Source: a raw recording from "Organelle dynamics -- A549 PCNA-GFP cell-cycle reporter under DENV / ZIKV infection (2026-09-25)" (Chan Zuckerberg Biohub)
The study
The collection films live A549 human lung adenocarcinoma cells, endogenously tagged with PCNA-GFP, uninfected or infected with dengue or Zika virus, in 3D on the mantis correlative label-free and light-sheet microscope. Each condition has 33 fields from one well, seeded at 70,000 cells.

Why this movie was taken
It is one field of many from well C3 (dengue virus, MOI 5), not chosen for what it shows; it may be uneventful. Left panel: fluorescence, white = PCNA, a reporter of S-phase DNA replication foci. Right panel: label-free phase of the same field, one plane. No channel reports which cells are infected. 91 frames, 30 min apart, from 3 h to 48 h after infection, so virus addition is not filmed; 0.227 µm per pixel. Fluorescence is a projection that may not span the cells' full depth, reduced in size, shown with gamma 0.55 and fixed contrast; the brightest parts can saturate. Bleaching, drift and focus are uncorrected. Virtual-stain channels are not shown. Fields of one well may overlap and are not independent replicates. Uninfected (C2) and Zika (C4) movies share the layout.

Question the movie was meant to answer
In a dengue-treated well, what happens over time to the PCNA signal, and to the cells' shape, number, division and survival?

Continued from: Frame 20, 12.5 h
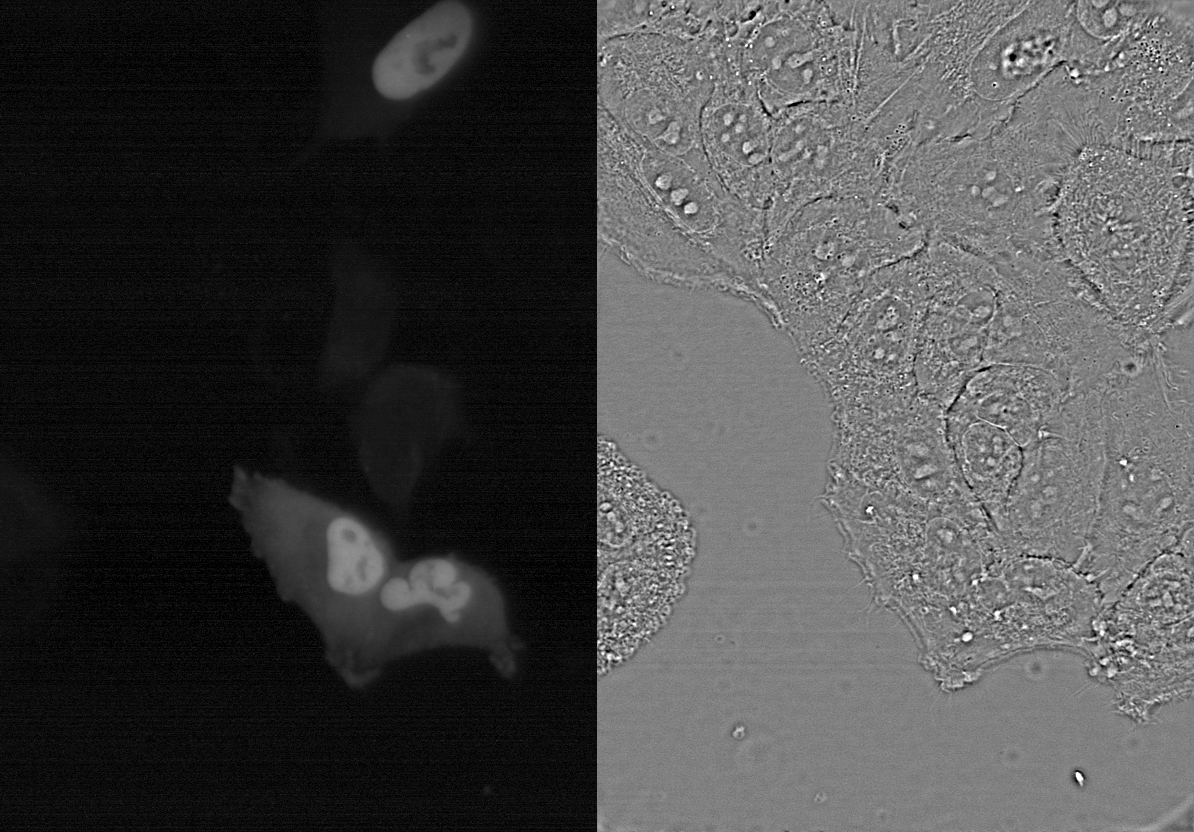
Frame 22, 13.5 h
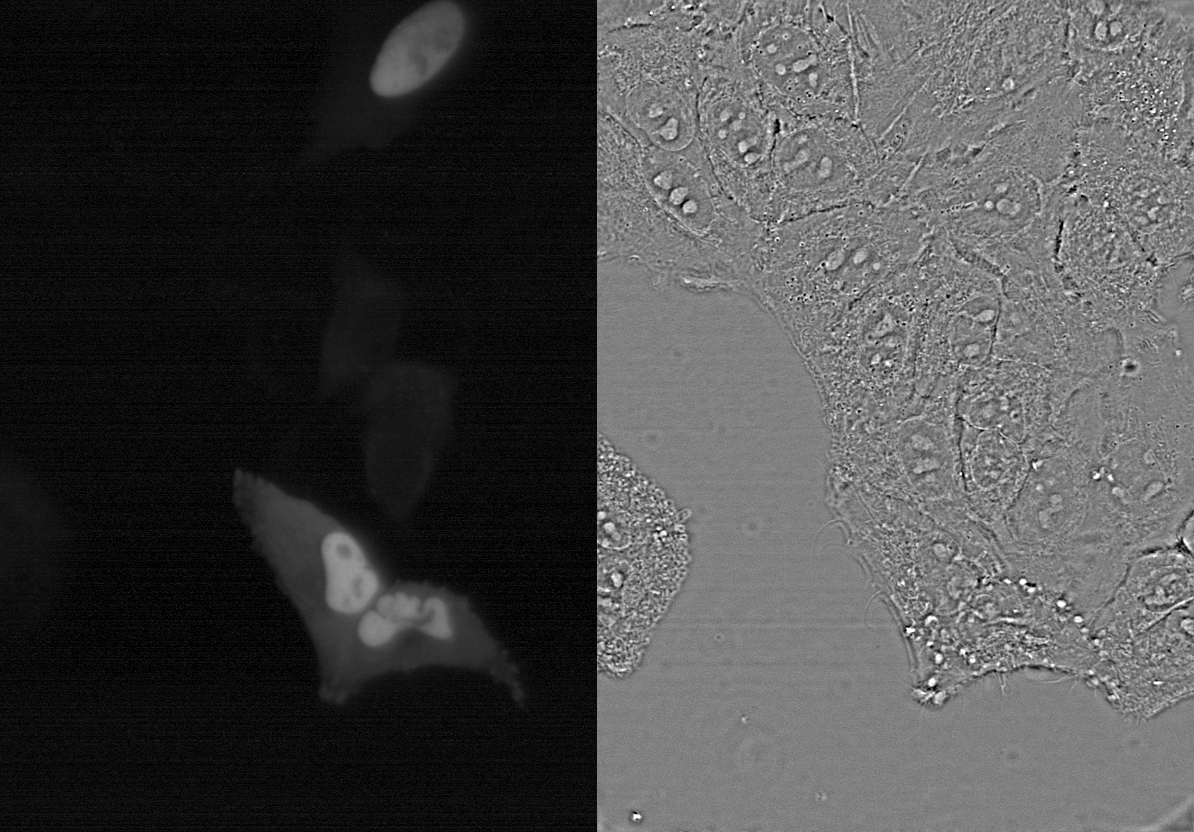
The deep-island cell that was contracting at 12.5 h has divided, which supports the prometaphase reading. By 13 h it is two compact, touching bodies tethered by retraction fibres, and by 13.5 h both have respread with visible nuclei. An unlabelled cell can therefore complete mitosis within about an hour.

The upper labelled cell is probably leaving G2 for prophase. Its last PCNA speck is gone by 13 h, and at 13.5 h its PCNA turns mottled and its nucleolar gap blurs, as in the first cell before mitosis. The nucleus is still intact, and a focus shift could contribute.

The right-hand daughter blebs again at 13 h, with refractile granules across its surface that then lie mainly along its margins by 13.5 h. Its nucleus folds further, and its sister's also becomes notched, so cytoskeletal forces may be deforming both. Early apoptosis or virus-induced stress is possible, but the cell stays spread and keeps PCNA concentrated in its nucleus, so death is not established.

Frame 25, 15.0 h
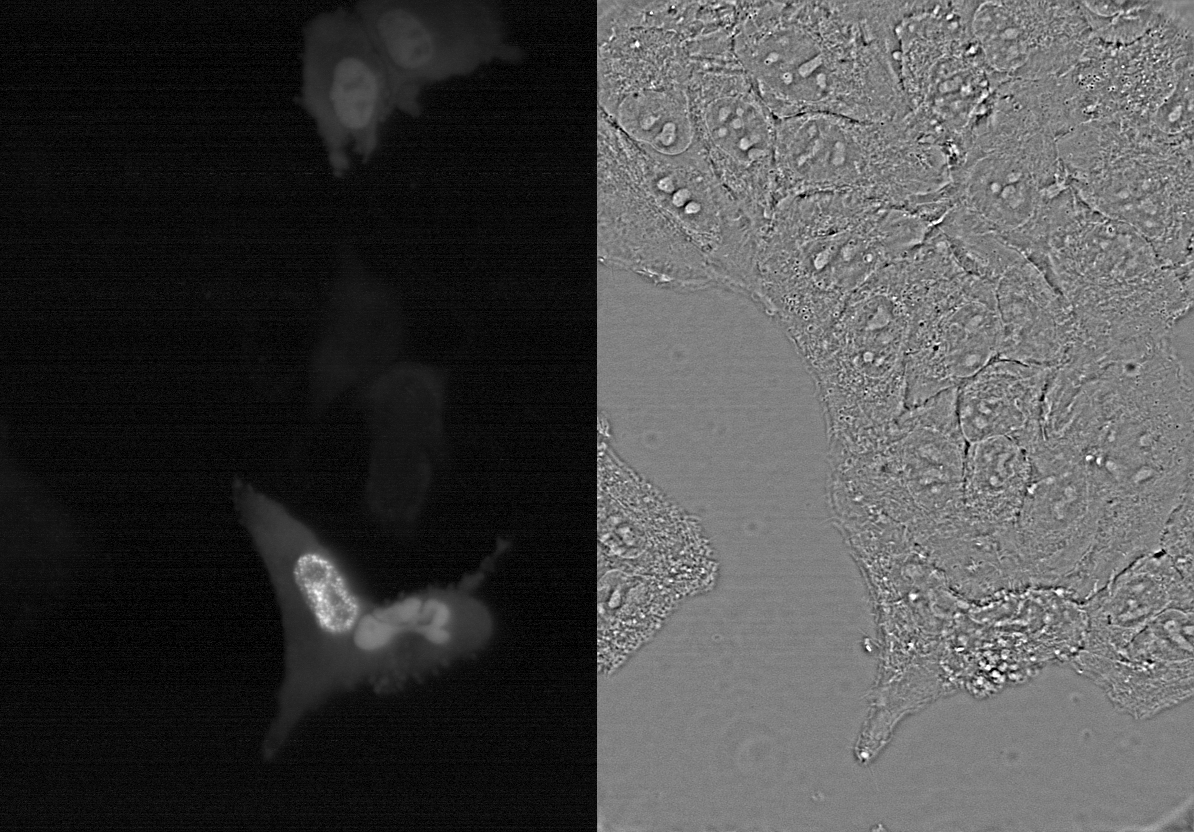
The left-hand daughter of the lower cell has left G1 and begun copying its DNA. PCNA is smooth in its nucleus at 14 h, forms faint puncta by 14.5 h, and by 15 h is loaded into many bright foci across the nucleus and along its rim. That is about 5 h after mitotic exit, so this cell shows no G1 arrest.

Its sister still has no foci. Its deeply lobed nucleus persists while the cell calms at 14 h, then contracts and blebs heavily again, probably through actomyosin tension. Abnormal segregation or stress could be delaying it, but normal sister variability is also possible. Nuclei sharing cytoplasm usually enter S phase together, so this asynchrony supports completed cytokinesis.

The upper cell confirms the prophase reading: it is round at 14 h, with dispersed PCNA and a dark metaphase bar, and becomes two blebbing, respreading daughters by 14.5 h. By 15 h their nuclei are re-importing PCNA around dark nucleoli. Dengue exposure has not stopped division here.

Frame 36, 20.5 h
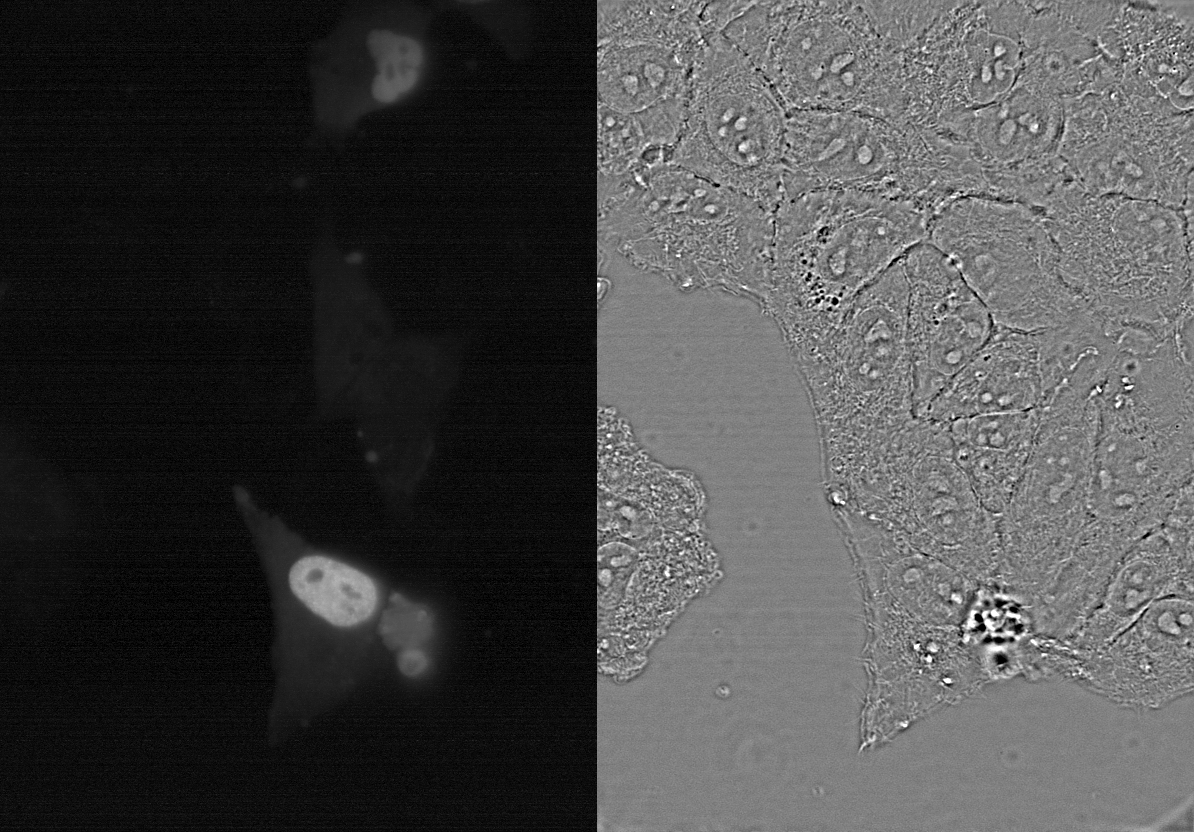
The right-hand daughter dies, probably by apoptosis, while its sister keeps replicating. It is still spread at 18 h, with PCNA concentrated in its lobed nucleus, but by 18.5 h it has collapsed into a heavily blebbing mass. By 19.5 h the nuclear boundary is lost and the remains are breaking into rounded bodies; they shrink further by 20.5 h. Retained PCNA argues against immediate lysis. It died without ever forming replication foci; uneven chromosome segregation, stress or infection could each explain that.

The sister's nucleus enlarges about 1.2-fold. Its foci are sharpest at 15-16 h, along the nuclear rim and around nucleoli, then become denser and finer, and at 20.5 h the nucleus looks nearly smooth. Its mother's foci ran the other way, from fine to few and coarse, so completed S phase is unproven here.

One upper daughter re-concentrates PCNA in an increasingly lobed nucleus without foci, consistent with G1; its sister slides out of the field by about 20 h and can no longer be followed.

From about 18 h an island cell accumulates vesicles or droplets beside its nucleus, perhaps through stress, though its nucleus stays intact. The island's upper margin retracts at 19.5 h and respreads with blebs at 20 h.

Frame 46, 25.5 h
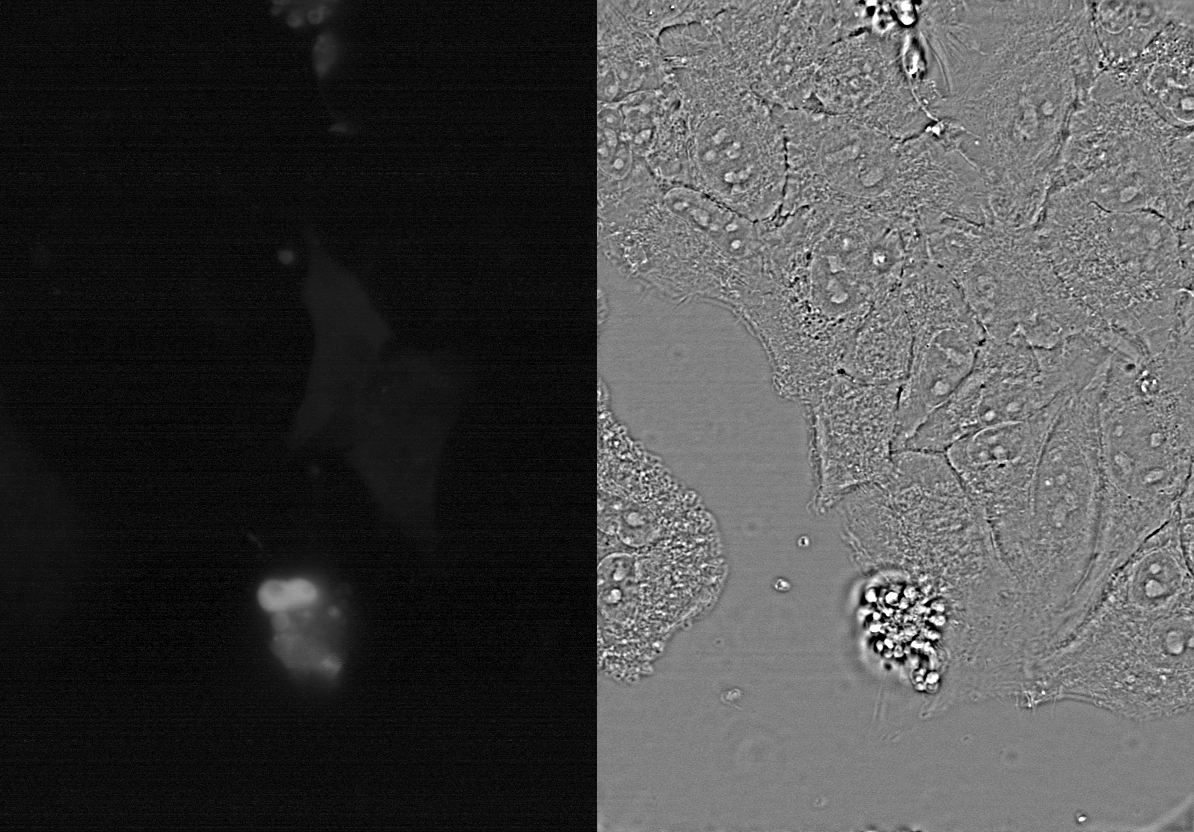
Two more brightly labelled cells die, probably by apoptosis, while unlabelled neighbours divide. In the surviving sister faint puncta return at 21 h, and from 21.5 h the nucleus is smooth for about 3 h without entering mitosis. If that was G2, it lasted longer than its mother's 1.5-2 h, perhaps through checkpoint arrest, but the nucleus stays smaller than either mother's was before division, so S phase may not have finished. It notches by 22 h and is bilobed by 23-24 h, buckles as the membrane blebs at 24.5 h, and by 25.5 h the cell has rounded into a blebbing mass around a small, bright, two-lobed nucleus. PCNA concentrated there, with no metaphase-like dispersal, favours nuclear shrinkage over mitosis, though its dead sister's remains probably overlap it.

The upper daughter dies faster: still spread with a lobed nucleus at 23 h, it is a clump of blebs by 23.5 h and does not respread. Lobing alone does not predict death, since uninfected daughters in this collection with similarly lobed nuclei could still replicate, and one divided.

At least three unlabelled cells pass through probable mitosis. One contracts at 23 h and leaves smaller nuclei by 24 h, and two hold plates at 25 h and are flat by 25.5 h. Infection, inherited damage or light stress on PCNA-GFP-bright cells could explain the selective deaths; this movie cannot separate them.

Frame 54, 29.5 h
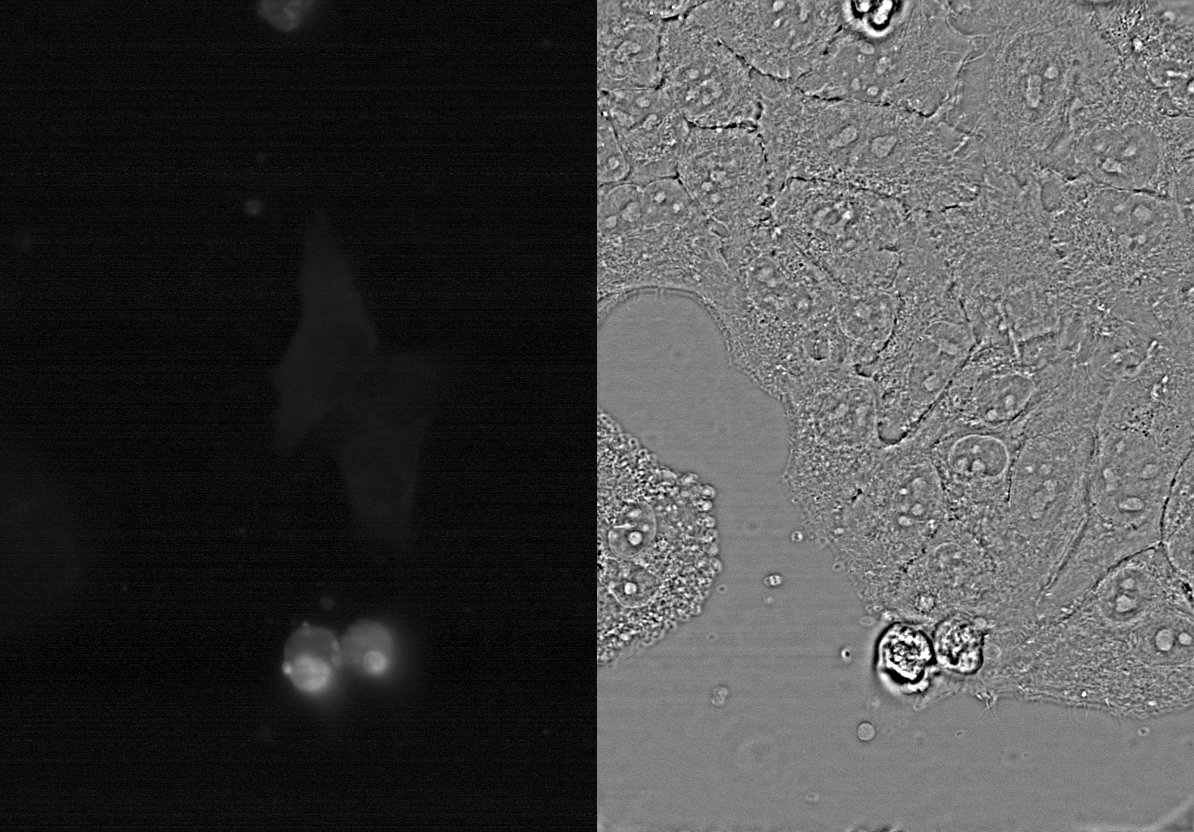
The two dying sisters are passing from active blebbing into compact remains. At 25.5 h they overlap, but by 26 h they separate into two bodies, which supports my view that the earlier sister's remains lay against the second. The second sister's two-lobed nucleus rounds into a single compact mass, and over the next hours the cauliflower-like blebs give way to two rounder bodies by 29 to 29.5 h. Each keeps a brighter PCNA inclusion in a hazier surround, one ring-like, perhaps nuclear remnants. Retained signal argues against rapid lysis, and neither body respreads, so a misread mitosis is unlikely.

Unlabelled neighbours keep dividing. One is round with a plate-like bar at 26 h and flat by 26.5 h, a brief mitosis whose daughters are not clear. In another, the nucleus turns granular at 27.5 h, the cell is round with a plate at 28 h, and two nuclei lie either side of a new border by 28.5 to 29 h, so this division is complete. Beside it a cell contracts at 27.5 h with nucleoli still visible and is flat by 28 h, probably without dividing. The island also advances into the open gap. Across it, the granular cell beads its margin with blebs at 29.5 h, possibly stress or a transient contraction; its nuclei look intact.

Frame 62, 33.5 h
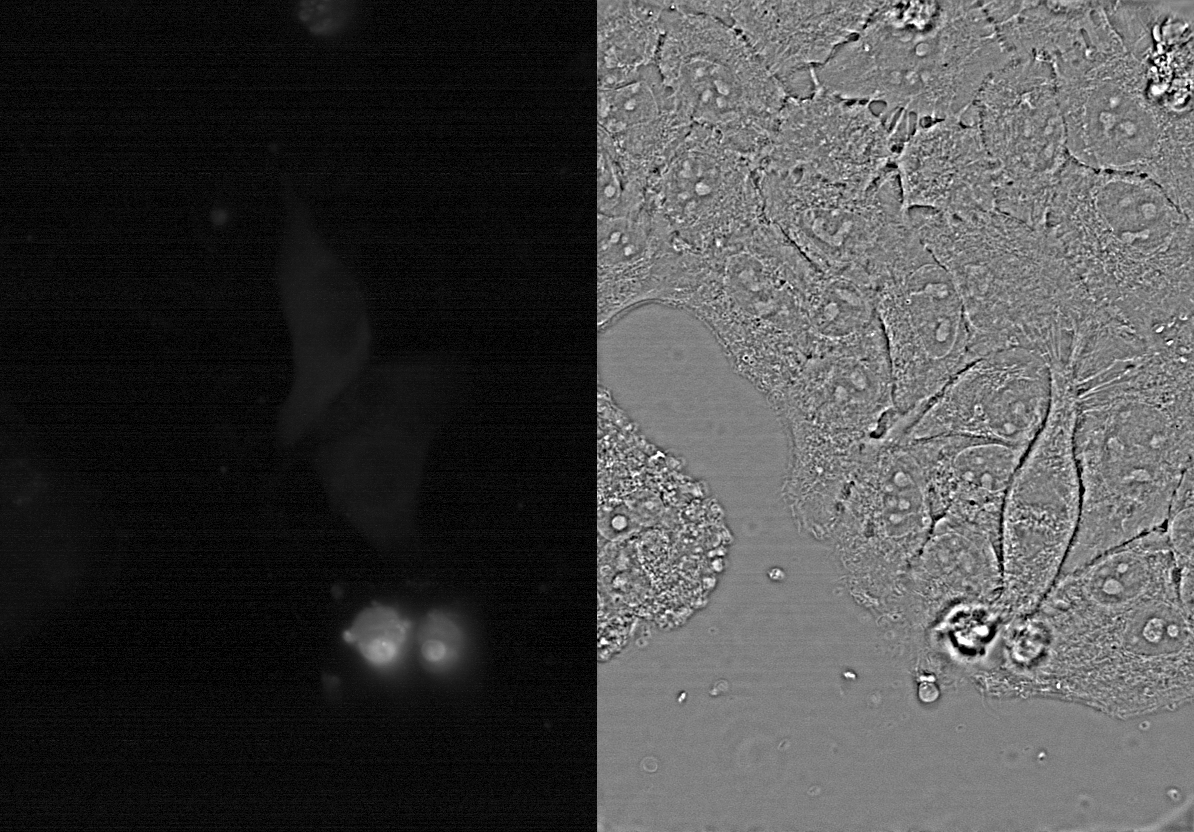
The unlabelled island keeps cycling beside the two dead sisters. A cell near its upper edge is contracted around a bar at 31 h and flat by 31.5 h, consistent with another brief mitosis. A second contracts by 33 h, and a cleft spanned by retraction fibres divides that area at 33.5 h; division is likely, but the daughters are not clear. Between 33 and 33.5 h a cell beside the remains narrows into a spindle shape with a granular band across it, probably an aligned plate, though simple contraction is possible.

The dead sisters shift along the island's edge without respreading. About 8 h after the second rounded up, they still hold PCNA, including the ring-like inclusion, so much of their protein remains trapped rather than released by full lysis.

Across the gap, the granular cell's margin is still blebbed after 4 h, weakening my transient-contraction idea and favouring sustained stress. A rough mass without clear PCNA appears over the upper island by 33 h, either drifting debris or an unlabelled dead cell.

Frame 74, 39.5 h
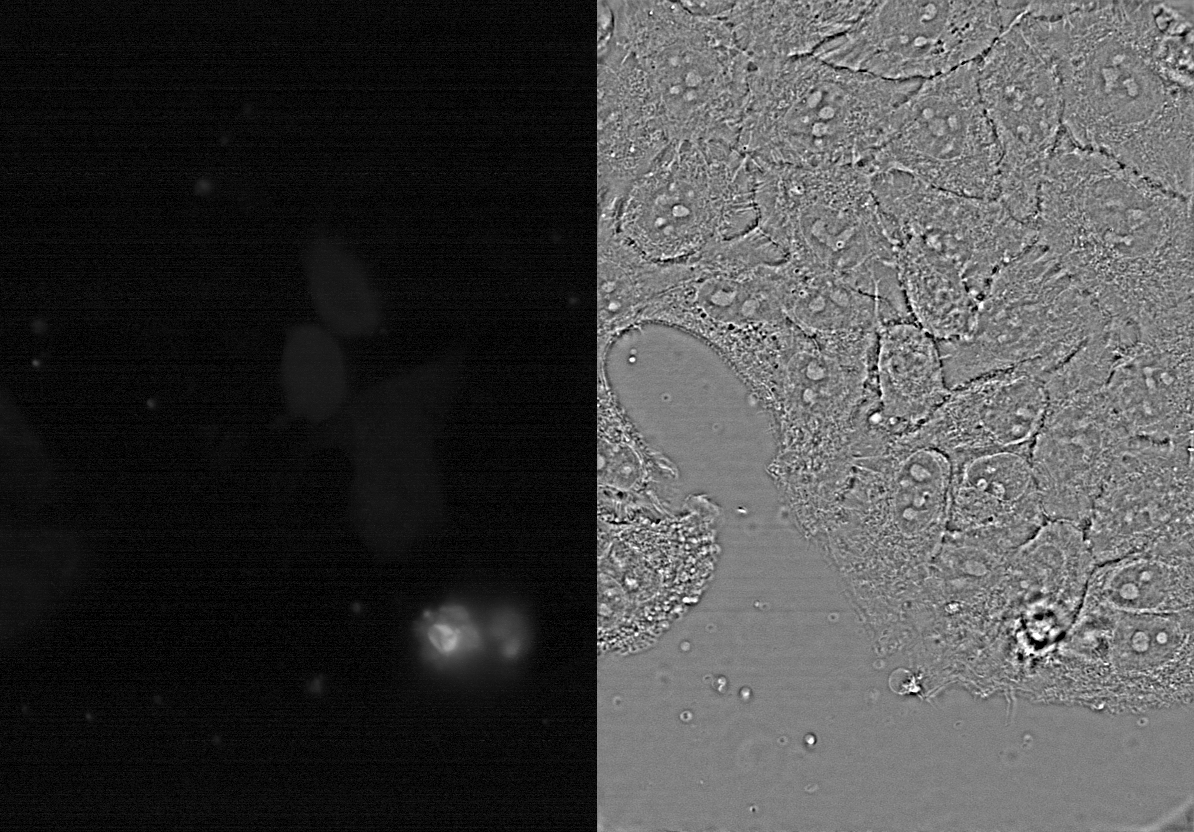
Two adjoining faint cells, the pair formed when one faint body split at 6.5 h, become vacuolated together. Large vacuoles ring the upper one's nucleus from 36 h and the lower one's by 37 h; they crowd the cytoplasm at 37.5 h, shrink by 38.5 h and are nearly gone at 39 h, with nuclei and spreading preserved. Swollen ER or endosomes are possible, and dengue can stress the ER in A549 cells (PMC2045667), but nothing here identifies the compartment or the cause.

The third faint cell divides. It stays elongated through 38.5 h, contracts at 39 h, and by 39.5 h is two compact ovals with matching beaded borders. Its faint signal still fills both bodies without marking nuclei, again suggesting little tagged PCNA. The cell with the granular band beside the remains is flat by 34.5 h, fitting a completed mitosis, and two more contract on retraction fibres at 35.5 and 36 h.

The dead sisters keep PCNA 14 h after the second rounded up. The left-hand body holds steady, while the right-hand one dims and recovers repeatedly, so defocus and movement explain its changes better than leakage.

Across the gap, a cleft opens between nuclei from 34.5 h and widens by 39.5 h, so my "granular cell" was at least two cells. The upper one's margin smooths while the lower still blebs, so stress is neither uniform nor clearly lethal.

